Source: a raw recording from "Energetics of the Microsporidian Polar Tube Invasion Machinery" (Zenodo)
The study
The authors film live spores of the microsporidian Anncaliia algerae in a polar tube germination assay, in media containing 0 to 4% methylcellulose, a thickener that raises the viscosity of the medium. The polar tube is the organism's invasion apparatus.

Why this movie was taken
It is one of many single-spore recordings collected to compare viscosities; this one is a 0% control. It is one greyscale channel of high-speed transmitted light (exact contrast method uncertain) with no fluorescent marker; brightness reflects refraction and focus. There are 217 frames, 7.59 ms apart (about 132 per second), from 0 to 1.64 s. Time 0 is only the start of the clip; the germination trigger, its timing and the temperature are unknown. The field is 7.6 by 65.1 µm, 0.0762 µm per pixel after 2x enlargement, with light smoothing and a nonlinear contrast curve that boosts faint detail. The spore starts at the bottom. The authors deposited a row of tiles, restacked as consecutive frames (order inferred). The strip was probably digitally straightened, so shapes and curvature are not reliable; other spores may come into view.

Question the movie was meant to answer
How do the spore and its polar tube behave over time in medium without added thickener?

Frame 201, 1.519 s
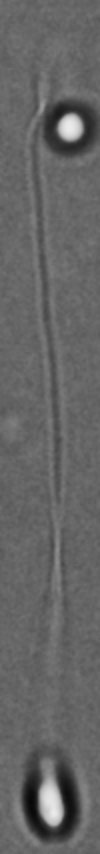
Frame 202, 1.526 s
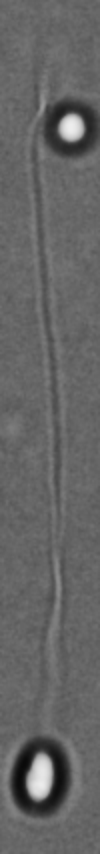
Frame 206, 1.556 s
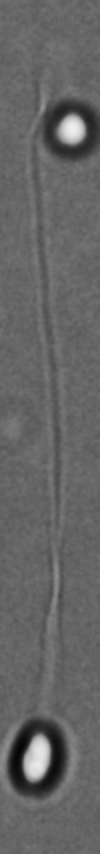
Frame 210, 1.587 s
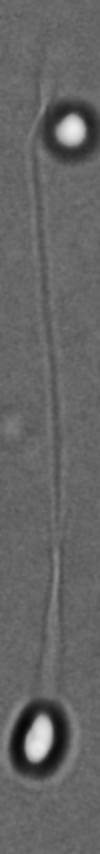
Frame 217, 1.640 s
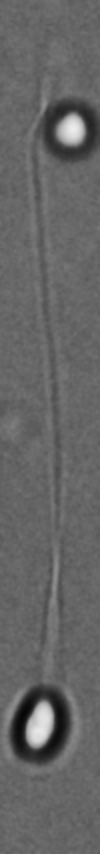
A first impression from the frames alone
A loss-of-contrast front runs along the shaft at roughly 1 mm/s while the distal body fills. Seen: after the body appears, the shaft loses about half its contrast. At 1.496 s the spore-side half is already faint while the distal half is still strong, and by 1.519 s the distal half has faded too. The earlier frame-by-frame note put the main passage at about 30 ms. Inference: tens of µm in 30-50 ms is of order 1 mm/s, similar to the flow speed implied by the body's growth. Two separate readouts agreeing suggests the trailing edge of dense cargo leaving the tube. A narrowing tube wall or a tilting shaft could contribute.

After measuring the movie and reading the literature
Fading front sweeps down the parasite's injection tube
In two of four filmed tubes that released their contents, the tube turned faint first near the spore and then farther along, at about 1 mm per second, as if the tail end of the load were passing; the cause of the fading was not tested directly.

A microsporidian spore fires a hollow tube and sends its contents through it, to emerge as a round body at the far end. What cannot be tested here comes first: nothing labels the contents or the tube wall, and the tube is thinner than the resolution, so why it fades is inferred.

What is seen is firm in this movie. The body becomes clear at frame 192. Shaft contrast then drops to 80% at frame 194.6 near the spore and at 198.3-198.4 some 30 um farther on, or 1.13 mm/s, interval 0.95-1.38. The order holds without shift search and without any template, and a simulated simultaneous fade with the same noise does not produce it. The fleck, background and noise are steady, and the spore barely moves before frame 199.

Some measurements went the other way. A single-sigmoid fit showed no delay in the distal shaft. Finer blocks that included the focus-crossover rows gave no significant front at the 80% level. Only the first 40% or so of the loss travels from the spore; at the 50% level the order reverses, so the second stage is neither part of the front nor cleanly simultaneous.

Counting this movie, four tubes released a body, and all four faded. The front is robust in two: this one and 0% spore 3, at 0.81 mm/s. In 0% spore 8 it appears only at the 80% level with the end blocks dropped; other levels show no order or the reverse, and the tube moves sideways. In the 4% spore the clip ends during the fade and too little shaft is usable, so viscosity cannot be compared. Two tubes without a body did not fade suddenly.

The most likely reading is the rear of dense sporoplasm leaving the tube, coupled with narrowing, at about 65%. Filled tubes are wider and denser than empty ones in frozen snapshots of another species. A pure narrowing wave remains possible. The first reader's agreement with body growth is weak, because apparent volume depends on which edge is measured and the dark rim exceeds a whole spore.

The source paper follows tube length, stained nuclei and spore buckling; I found no contrast front in the parts read. The nearest work tracks nuclei near 270 um/s at 50 ms sampling, too coarse for this sweep. What is left as new is the fast spore-first front in two tubes. A 1992 expulsion study could not be opened. Next: linear-intensity originals from all releasing spores, with a wall or cytoplasm dye.

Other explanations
1. Travelling wall narrowing or elastic recoil with little change of contents: same order and timing; not excluded; about 20% as sole cause, likely as a partner.
2. Dense cytoplasm replaced by watery or vacuolar fluid: a variant of the best explanation, not distinguishable.
3. Tilt, straightening or focus shift: the main spore is nearly still before frame 199, fleck and background are steady, and spore 3 shows the same order in a tube of opposite contrast. But spore 8's tube visibly moves sideways during its fade and its order depends on that correction, and the main late loss overlaps the spore jerk. About 10% for the front; more for the late loss.
4. Illumination, camera or display: about 1%.
5. Pressure release from the opened tip: predicts tip-first. The main front is opposite, but early distal dips and tip-first order at low thresholds in the main movie and spore 8 leave a small role; about 4%.

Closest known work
NEAREST: PMC7526891 (opened), same species: three phases, body emergence, nuclei at 270 +/- 115 um/s with a pause, nuclear kymograph at 50 ms. Same event; it tracks nuclei, not the rear of the bulk contents, and 50 ms would not resolve a 30 ms sweep. Left as new: a label-free spore-first fading front at 0.8-1.1 mm/s in two tubes.
PMC10942582 (opened): spore buckling to drive final expulsion; no contrast front found.
PMC10931468 (opened): cargo-filled tubes >120 nm with a thin wall, empty <120 nm with a thick wall; static snapshots, other species.
PMC10381864, PMC10468886 (reviews, opened by keyword): tube widens up to 600 nm for cargo; no front found.
Frixione et al. 1992 (cited in these, not openable): sporoplasm expulsion dynamics; priority unverified.

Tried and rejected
COULD PROCESSING PRODUCE IT? Template and shift search: no, the front survives without either in the main movie and spore 3, and a simultaneous fade plus measured noise does not give it. Block averaging: no, the same null includes it. Smoothing and the asinh curve alter amplitudes, not the order of arrival to any extent seen; not tested on raw data. Straightening could bias distance, hence speed, but should not create a time order; path length and depth are uncertain. The frame order was inferred from a tile row, and the smooth kymograph supports it.
REJECTED: claim that spore 8 confirms the front; claim that the second loss is simultaneous; body volume as a second readout; viscosity comparison. Single-sigmoid timing is reported above as contrary. Lateral-SD kymographs failed where neighbours share rows; the first spore 8 path made detours and its distal path missed the tube.

